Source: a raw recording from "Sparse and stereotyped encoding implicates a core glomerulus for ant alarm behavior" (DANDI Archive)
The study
The authors image odour-evoked calcium signals in the antennal lobe, the brain's first smell centre, of living clonal raider ants (Ooceraea biroi). They ask how alarm pheromones are represented across glomeruli and how alike this is between individuals.

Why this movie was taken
It is one of many trials in which ants received an alarm pheromone, a general odorant or paraffin oil (negative control). Here a transgenic worker, 98-104 days into adulthood, received 0.75% 6-methyl-5-hepten-2-one, an alarm pheromone, from 2.3 to 7.3 s. GCaMP6s is in olfactory sensory neuron axons and brightens as calcium rises. Right antennal lobe, two-photon; up is lateral and right anterior, though the picture may be rotated or mirrored. Left panel: fluorescence, with dim planes brightened. Right panel: rise over the first two volumes, black 0% or less to white +150%; falls are not shown, and movement or depth drift can cause speckle, patches or bright edges. Each frame is a maximum projection of 8 of 33 planes (35-140 µm deep, 15 µm apart), so depth is lost. 40 volumes, about 1.2 s apart, 0 to 47.18 s; 0.385 µm per pixel. Sideways movement was corrected; bleaching was not. The recording was not chosen for what it shows and may be uneventful.

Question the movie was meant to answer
Does calcium in the antennal lobe change around this odour pulse, and if so where, when and for how long?

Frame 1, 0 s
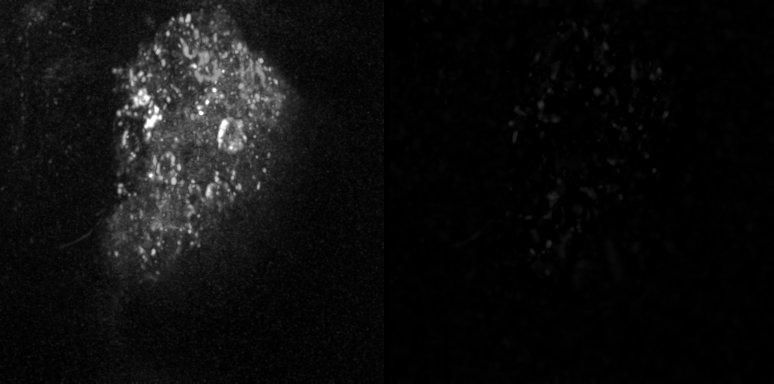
The filmed tissue is the right antennal lobe of a living ant, where axons of olfactory sensory neurons arrive from the antenna. In insects generally, neurons with the same odorant receptor converge on one glomerulus, a ball of neuropil where they synapse onto projection neurons and local interneurons; this species has roughly 500. Odorant binding opens receptor channels in the antenna, spikes travel down the axons, and voltage-gated calcium channels open at the terminals, driving transmitter release. GCaMP6s reports that presynaptic calcium, so an active glomerulus should brighten as a unit. The coming alarm pheromone pulse tests which glomeruli its receptors feed, and for how long.

The lobe is now at rest, more than two seconds before odour. Sensory axons fill it with uneven fluorescence: fine puncta, probably terminal swellings or reporter aggregates, a ring-like profile near the centre, probably the rim of one glomerulus, and an intense cluster at one margin. This brightness mixes reporter amount, resting calcium and stacked depths, so it does not identify active glomeruli. The change map holds only faint, scattered specks with no glomerulus-shaped rise; because this volume belongs to the baseline itself, near-zero change is expected and cannot rule out steady spontaneous firing.

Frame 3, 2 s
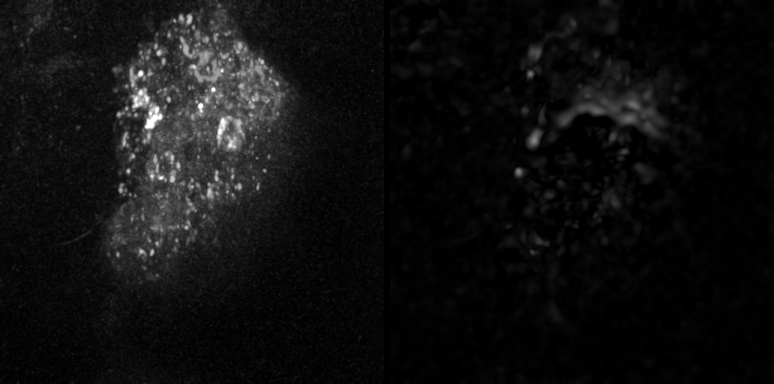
The lobe has probably shifted slightly in depth as odour delivery begins; I do not yet see a convincing glomerular response. A modest rise appears abruptly as an arched band across much of the lobe, with a sharp inner edge, plus isolated spots along one margin. Axons of one receptor type should brighten as a compact ball, whereas this band crosses many glomeruli. The sensory axons also look different: the ring-like glomerular profile loses its intense rim and looks more evenly filled, and several puncta below it fade, as if slightly different planes were now sampled. Muscle contraction or haemolymph pumping could move the brain this way.

The coincidence with the valve is weak evidence of a link. The first two volumes define the baseline, so they look quiet by construction, and any drift first shows in this one. The tissue was already moving before odour: a fine strand outside the lobe nearly vanishes at 1 s and is back at 2 s.

Calcium is not excluded. This volume starts at about 2.4 s, just after the valve opens, so early sensory firing could lie hidden in the band. True odour-driven calcium should settle into glomerulus-shaped patches and outlast this shift.

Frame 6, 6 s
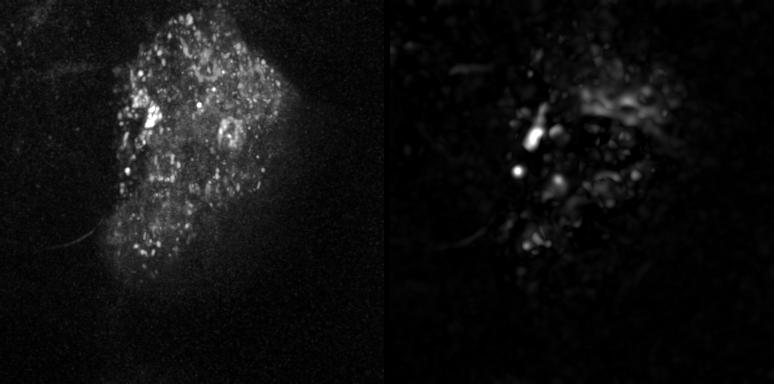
Two small sites along one lobe margin keep brightening through the odour pulse, which makes them the best candidates so far for pheromone-driven calcium. Both were faint at 2 s, climbed over the next two volumes and held near the top of the scale at 6 s. Sensory axons firing steadily while odour drives their receptors would give this ramp and plateau. The earlier note was probably too quick to group these spots with the shift.

Movement remains a serious alternative. The elongated site borders the intense axon cluster, and the round one coincides with a single punctum, so a small depth change could brighten either. The arched band persists without growing, and a fine strand outside the lobe also brightens, suggesting that the brain has settled into a displaced position. A few weaker, rounder patches deeper in the lobe emerge by about 5 s and persist, possibly other glomeruli. Most axons show no rise. A decline after odour offset at 7.3 s would favour calcium.

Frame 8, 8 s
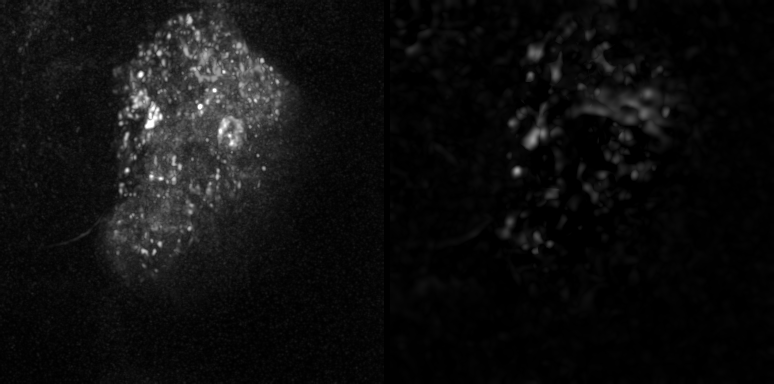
The two candidate sites on the lobe margin lose about half of their rise as the odour ends, the decline expected if pheromone-driven firing stops and terminals clear their calcium. Both drop together by about 7.3 s, the round one as its single punctum dims, then change little by 8 s, staying above baseline. The weaker patches deeper in the lobe also fade. GCaMP6s releases calcium slowly, over about a second or more, so a lingering signal is plausible.

The timing is not decisive, though. The main drop falls in the volume that starts around valve closure, so firing may already have been adapting, or the brain may have moved again. Movement has support: puncta in the lower-central lobe are rearranged, and new small patches appear along the upper margin at 7 s and stay at 8 s. The arched band outlasts the odour but also fades, by roughly a third between 6 and 8 s, so the decline is not confined to the two candidates, and a change of position could lower all three. Calcium at the two sites remains possible, not established.

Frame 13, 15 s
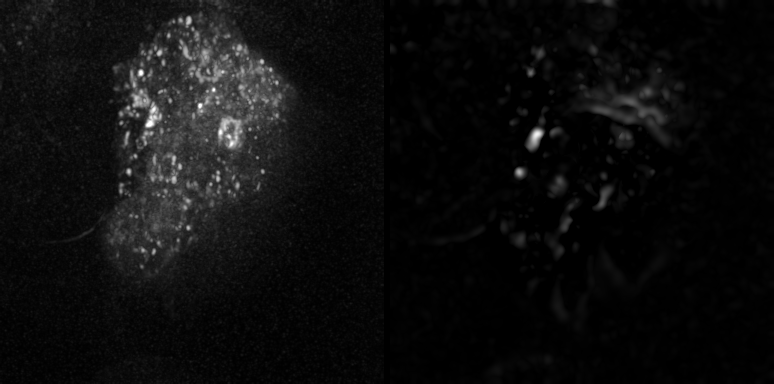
The two candidate sites on the lobe margin brighten again with no odour present, so their earlier decline is now weaker evidence for pheromone-driven calcium. Both are dim at 10 s, rebound together by 11 s, more than three seconds after odour offset, and the elongated one stays strong through 15 s while the round one slowly weakens. Terminals merely clearing calcium should have kept fading.

The brain probably moved back towards its position during the odour. As the sites rebound, the round site's punctum reappears and the bright puncta in the lower-central lobe give way to a ring of small ones; the upper-margin patches then fade. Later, faint curved streaks appear beyond the lobe edge, where calcium in these axons is an unlikely source.

Delayed or renewed sensory firing remains possible. A rounded, glomerulus-like patch deeper in the lobe strengthens at 12 to 13 s and weakens by 15 s. It lies at the same place as one of the weaker patches that rose at 5 to 6 s, so it too comes back without odour. Its return to much the same strength fits a recurring brain position as well as renewed firing.

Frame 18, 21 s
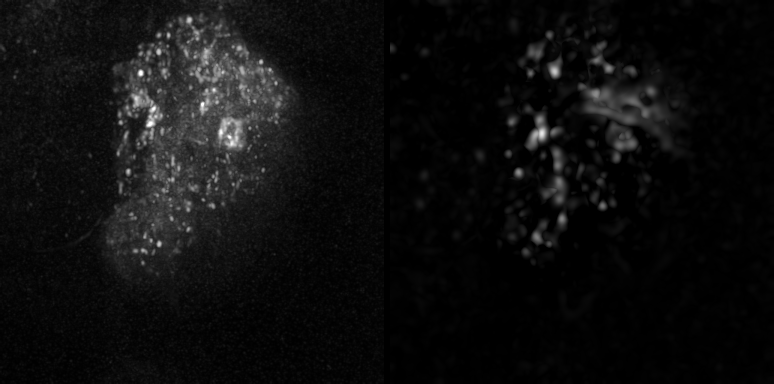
The lobe probably keeps moving in depth, and no response tied to the odour emerges more than eight seconds after offset. A patch over the ring of small puncta in the lower-central lobe strengthens at 16 s, weakens at 17 s and returns at 18 s, while the puncta themselves rearrange. Such back-and-forth switching in about a second fits a brain rocking between positions better than GCaMP6s, which dims more gradually. By 21 s the puncta ring has broken up, small rises are scattered across the lobe, the outlying strand has nearly vanished and the elongated marginal site is weaker and split.

The ring-like glomerulus near the centre is the exception worth watching. Its rise builds from 17 to 19 s and mostly holds at 21 s, covering the glomerulus as a unit, as calcium in convergent axons would. Late or spontaneous firing is possible, but its interior fills in as it did during the 2 s shift, so a different slice through it may explain the rise.

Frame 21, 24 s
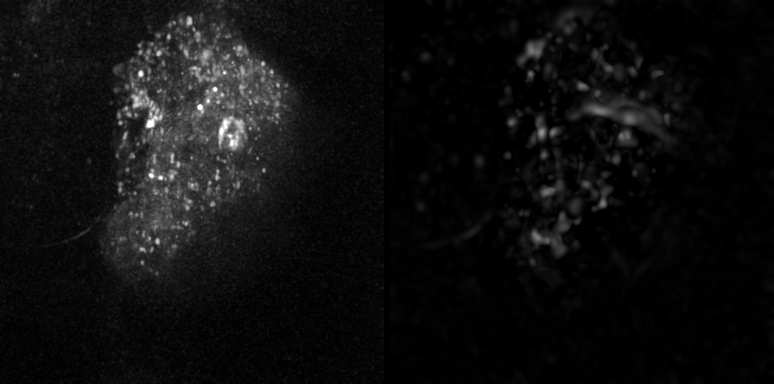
The lobe is probably rocking in depth, and the sensory axons show no new odour-locked response some 17 s after offset. The small rises scattered across the lobe at 21 s almost vanish at 22 s, return in nearly the same pattern at 23 s, then dim by 24 s in the upper lobe and at both marginal sites. Many axon groups are unlikely to load and clear calcium together that fast, since GCaMP6s dims slowly. The strand outside the lobe alternates the opposite way, clearest at 22 and 24 s, as expected if each position brings different tissue into the sampled planes; body muscle or haemolymph pumping could drive this.

The lower lobe breaks the pattern at 24 s. Its patches persist, and its overall fluorescence steps up by about a tenth while the upper lobe hardly changes. Brighter tissue entering the planes is the likelier cause, because the rise spans many glomeruli at once, but a diffuse calcium increase is not excluded.

The ring-like glomerulus weakens as a candidate for late firing. Its rise shrinks from most of the glomerulus to a small remnant by 24 s, while its bright rim and darker interior return, favouring a changed slice, although fading calcium is not excluded.

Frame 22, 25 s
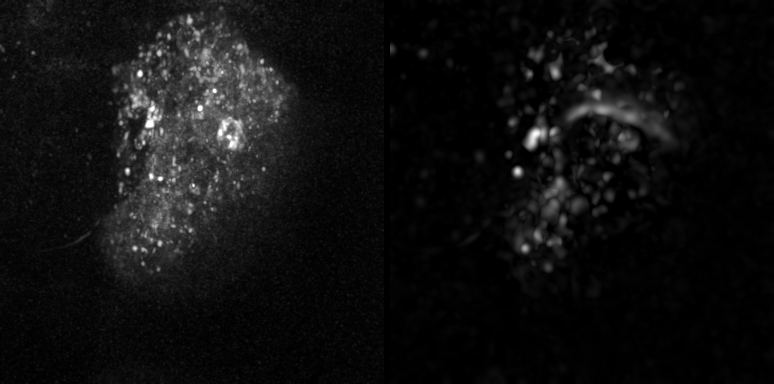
The two marginal sites brighten again together, about 18 s after odour offset, so this margin has probably moved back close to the depth it held during the pulse. Between 24 and 25 s the round site goes from nearly absent to strong as its single punctum reappears, and the elongated site beside the intense axon cluster recovers. The arched band regains its continuous, sharp-edged form, while the strand outside the lobe dims only slightly. The ring-like glomerulus again loses its crisp rim, and a weak rise fills more of its outline.

The lobe as a whole has not simply returned to its pulse position. Small rises now crowd the lower lobe, over roughly twice the area they covered at 24 s, and its overall fluorescence climbs further. Few of them were present during the odour, so the brain has probably tilted or deformed.

GCaMP6s can brighten within one volume, so a spontaneous burst in these axons is not excluded. However, firing would not readily explain why the punctum, band and glomerulus change together. This recurrence without odour further weakens both marginal sites as evidence of a pheromone response, though a small calcium rise during the pulse could still be hidden beneath the movement.

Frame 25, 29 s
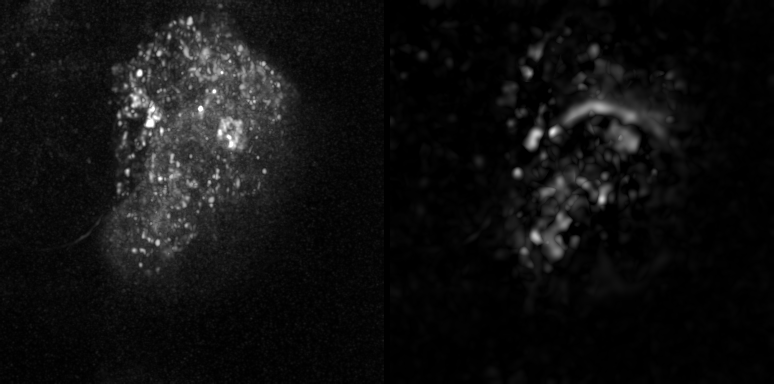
The ring-like glomerulus near the centre brightens again as a unit, some 20 s after odour offset, so late or spontaneous firing in its sensory axons stays possible. Its rise is patchy at 25 s, spreads at 27 s, covers almost the whole glomerulus at 28 s and mostly persists at 29 s. At 28 s the arched band dims and shortens while this glomerulus is at its most filled, so the two do not simply rise together.

That separation does not establish calcium. Puncta in the lower lobe rearrange over the same volumes, and new patches appear there at 28 and 29 s, so tissue is probably still sliding through the sampled planes. The band recovers at 29 s as the round marginal site weakens, while the elongated site changes less. These differing time courses suggest that my earlier picture of two alternating depths was too simple: the brain may tilt or deform, shifting each region differently. None of this is locked to the odour.

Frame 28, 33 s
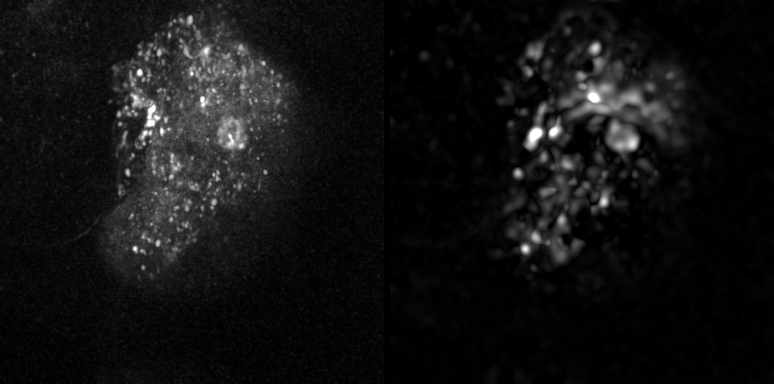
The brain probably makes another, larger shift near 33 s, because sites all over the lobe brighten within one volume, some 25 s after odour offset. From 29 to 31 s the changes are mostly flicker: the round marginal site weakens by about a third, while a small spot just inward of the elongated site nearly vanishes, then partly returns. At 33 s the elongated site and that inner spot become intense, but the round site recovers to only about half of its rise during the pulse. The arched band broadens and breaks up, and a very bright spot appears on it. That spot lies where a single punctum now looks stretched and displaced, and the clump of axons at the margin separates into a chain of puncta, so displaced structures can explain much of the rise. A widespread burst of sensory firing is possible, but would not rearrange puncta.

The ring-like glomerulus holds its rise throughout and strengthens at 33 s, even with a clearer rim. That weakens my earlier link between a crisp rim and a lost rise, and keeps slow or spontaneous calcium plausible here, but not pheromone-locked.

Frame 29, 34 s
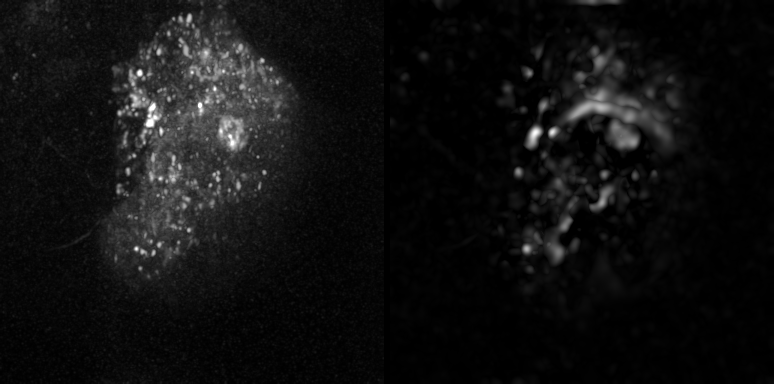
The brain has probably sprung most of the way back from its 33 s shift. The widespread rise collapses within one volume, and the very bright spot on the arched band disappears as its punctum returns to a compact form. GCaMP6s calcium could fall partly in that time, but such a complete loss at one spot, while its neighbours fade only modestly, fits displaced tissue better than a burst of sensory firing ending. The arched band regains its continuous form with a sharp inner edge, and narrow curved strips appear in the lower lobe, more like displaced boundaries than whole glomeruli. Fine filaments beyond the lobe also become visible, so different tissue is in the sampled planes.

The ring-like glomerulus stays raised almost as a unit, only somewhat dimmer. Surviving both the shift and the rebound keeps slow, spontaneous calcium plausible there, although a lasting depth offset would do the same. Some 27 s after odour offset, neither it nor the dimming marginal sites shows a pheromone-locked response.

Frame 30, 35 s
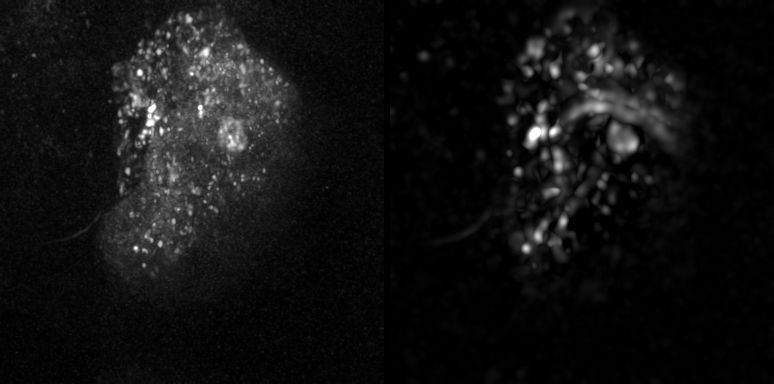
The brain has probably moved again rather than settling, so the recovery I described at 34 s was brief. Within one volume, small rises reappear across the upper lobe and along the margin beside the intense axon cluster, while the narrow curved strips in the lower lobe give way to separate spots. The strand outside the lobe also brightens sharply, so newly sampled tissue is a better explanation than many sensory axons firing together, though scattered spontaneous firing could be mixed in.

The elongated marginal site becomes intense while the round one changes little and stays at less than half of its rise during the pulse. The two candidates no longer rise in step, which argues against a simple switch between two depths and against one shared response.

The ring-like glomerulus stays raised as a unit while much around it changes, and its rim is clear. Slow spontaneous calcium remains plausible there, as does a lasting offset, but some 28 s after odour offset it is no evidence of a pheromone response.

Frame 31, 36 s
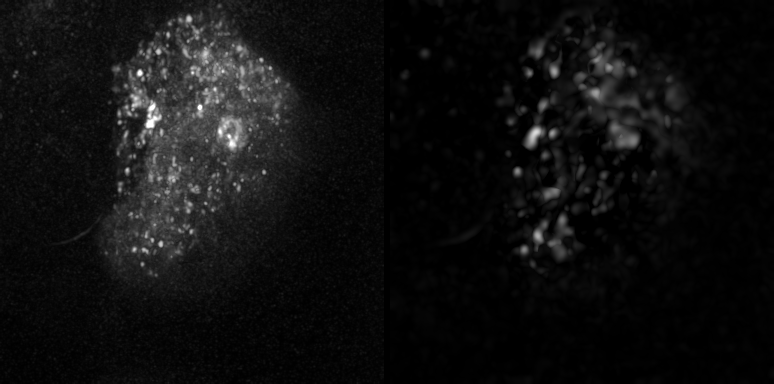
The brain has probably slid again, this time undoing much of the displacement that has held the arched band in place since 2 s. Within one volume the band dims and breaks into faint fragments, while a diffuse rise just above it, already present at 35 s, largely persists and a weak rounded patch becomes distinct near the adjacent lobe edge. Tissue moving through the sampled planes explains loss of a band across many glomeruli better than many sensory axons falling silent together.

The ring-like glomerulus no longer rises as a unit: its patch is dimmer and irregular, while its bright rim and dark interior are clear again. That favours a changed slice and weakens the case for slow spontaneous calcium there, though partial clearance could contribute. Both marginal sites weaken, the elongated one remaining brighter, and the outlying strand fades. The rounded edge patch could be a glomerulus firing spontaneously, but about 29 s after odour offset it is not evidence of a pheromone response.

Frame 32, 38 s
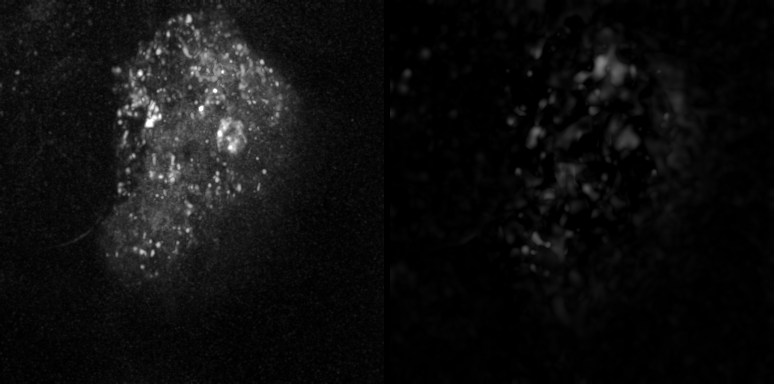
The brain has probably slid back towards the depth it held before the odour, because most of the rises accumulated since 2 s now shrink together. The arched band is gone, the diffuse rise above it has mostly faded, and both marginal sites are weak. Meanwhile, the pattern of puncta below the ring-like glomerulus and along the margin looks more like the pre-odour lobe than in any volume since about 10 s. Calcium clearing from sensory axons could dim the map, but would not restore that arrangement.

The return is incomplete. The brightest punctum that lay below the ring-like glomerulus before odour does not come back. The glomerulus keeps only a small, dim patch of rise inside a bright, fuller outline, and the puncta in the lower-central lobe regroup beneath a faint new patch. The rounded patch by the lobe edge gives way to weak haze, so it gains no support as a firing glomerulus. A pair of adjoining patches in the upper lobe holds or slightly strengthens; spontaneous firing is possible there, but some 30 s after odour offset, it is not a pheromone-locked response.

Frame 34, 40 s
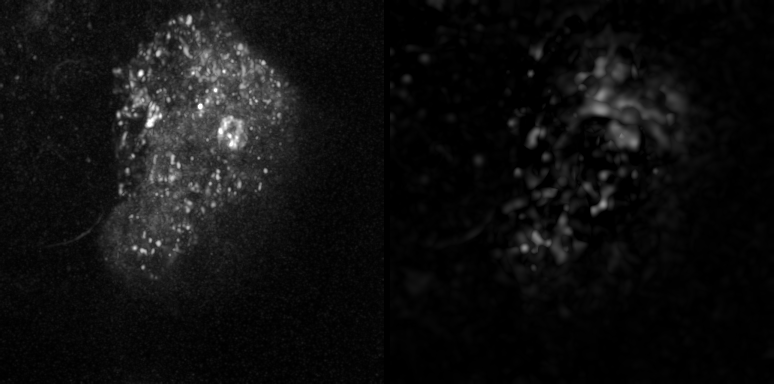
The brain continues its return towards the pre-odour depth at 39 s, then probably rocks out of it again by 40 s. At 39 s the margin, the lower lobe and the upper lobe resemble their pre-odour state more closely than at any time since the first volume of the pulse, and with them the scattered lower-lobe spots and both marginal sites lose nearly all their rise. The arched band is the exception: it reappears as a thin line with a sharp inner edge, so this part of the lobe shifts differently from the rest. By 40 s the elongated marginal site and many of the spots are partly back, the strand outside the lobe is clear again, and the band has thickened and branched. Sensory axons could brighten this fast, but GCaMP6s would not normally dim and recover in so many places in about a second, so shifting tissue fits better.

The ring-like glomerulus nearly loses its rise, then regains a stronger patch over much of its outline, as its shape becomes more compact. A new slice probably explains this; spontaneous calcium is possible. Some 32 s after offset, nothing here is locked to the pheromone.

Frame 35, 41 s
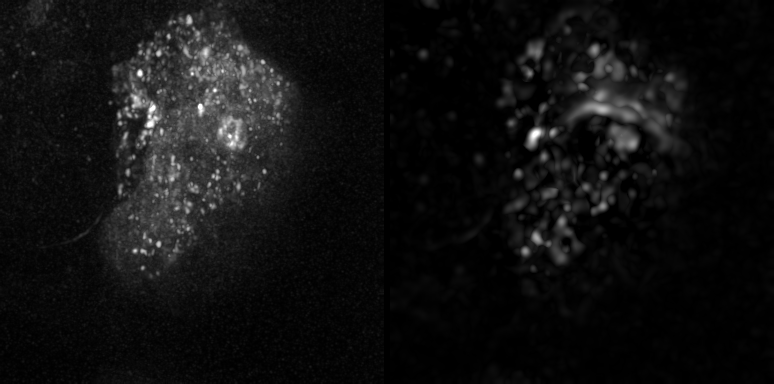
The brain has probably slid back into the displaced position that recurs through this recording, roughly 34 s after odour offset. Within one volume the arched band, branched at 40 s, is again mostly a continuous arc with a sharp inner edge. The elongated marginal site beside the intense axon cluster jumps to near the top of the scale, and small spots appear over much of the lobe. GCaMP6s can brighten this quickly, so a spontaneous burst in the axons at that site is possible. However, the square group of puncta in the lower-central lobe breaks up at the same moment, and the axon cluster itself changes outline, which calcium alone would not do.

The ring-like glomerulus keeps its rise at about the same strength, but as a rounder patch covering more of it, while its rim dims. A changed slice fits this best; slow spontaneous calcium is not excluded. The marginal site reaching such brightness without odour again undercuts its rise during the pulse as pheromone evidence.

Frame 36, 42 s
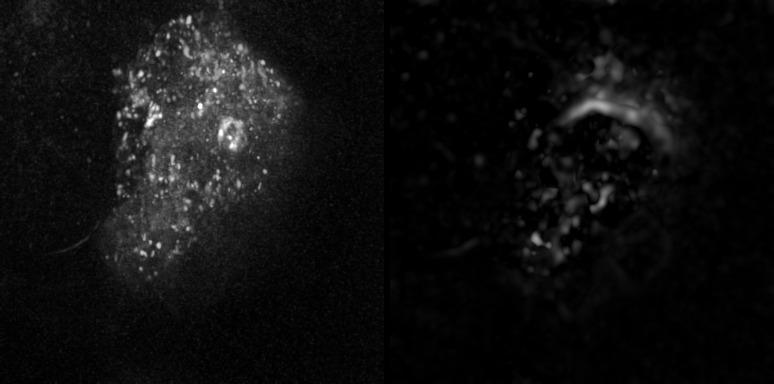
The brain has probably slid and deformed again, some 35 s after odour offset, rather than staying in the displaced position I described at 41 s. Within one volume the elongated marginal site falls from near the top of the scale to a weak remnant, and most small rises in the upper lobe fade, yet the arched band persists as a smoother, sharp-edged arc. GCaMP6s could lose part of a brief spontaneous burst in that time. However, the strand outside the lobe sharpens, curved strips form among the lower-lobe puncta, and faint streaks appear beyond the lobe edge, so moving tissue explains more of the pattern.

The ring-like glomerulus dims to a patchy rise as its bright rim and dark interior return, favouring a different slice over calcium clearing, though both could contribute. Band and marginal site parting company shows that regions shift unequally; nothing here is locked to the pheromone.

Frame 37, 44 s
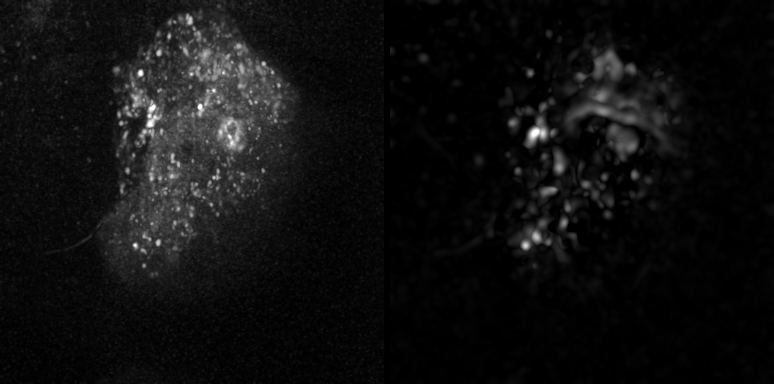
The brain has probably deformed again, about 36 s after odour offset, and brings back the elongated marginal site lost at 42 s. Within one volume the site beside the intense axon cluster returns to near the top of the scale, and separate spots replace the curved strips among the lower-lobe puncta. The arched band dims and splits into strands. A spontaneous burst of sensory firing could brighten the marginal site this fast, but the puncta regroup and the axon cluster changes outline too. The site has now fallen and recovered in successive volumes, faster than GCaMP6s calcium usually clears, which favours movement.

The ring-like glomerulus rises again as a rounded, nearly whole unit, although its beaded rim and dark interior stay clear. My 42 s note therefore leaned too much on rim appearance: slow spontaneous calcium remains possible here, as does a new slice, but a pheromone-locked response is not supported.

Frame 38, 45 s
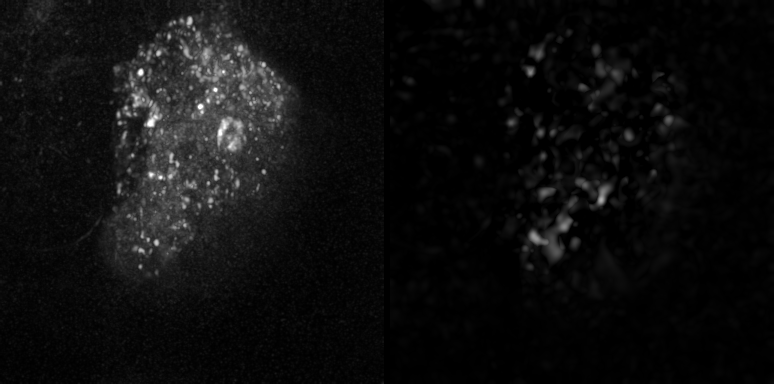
Parts of the brain have probably slid back towards their pre-odour depth, so the rises on the arched band, the elongated marginal site and the ring-like glomerulus collapse together within one volume. Sensory axons falling silent would dim gradually as GCaMP6s releases calcium, and would not reshape anatomy. Here the axon cluster beside the marginal site shortens into a compact clump, the strand outside the lobe fades, and lower-lobe puncta regroup.

The return is more partial than at 38 to 39 s. The margin and the tissue around the ring-like glomerulus regain some of their pre-odour pattern, but the lower lobe does not: bright patches persist there, some newly elongated, and small rises remain scattered elsewhere. The lobe is deforming rather than moving as one block.

The ring-like glomerulus keeps only a small spot of rise inside a fuller, bright outline. Losing a nearly whole-unit rise this fast, alongside a changed profile, weakens the slow spontaneous calcium I kept open at 44 s, though a small contribution is not excluded. Some 38 s after odour offset, nothing here is locked to the pheromone.

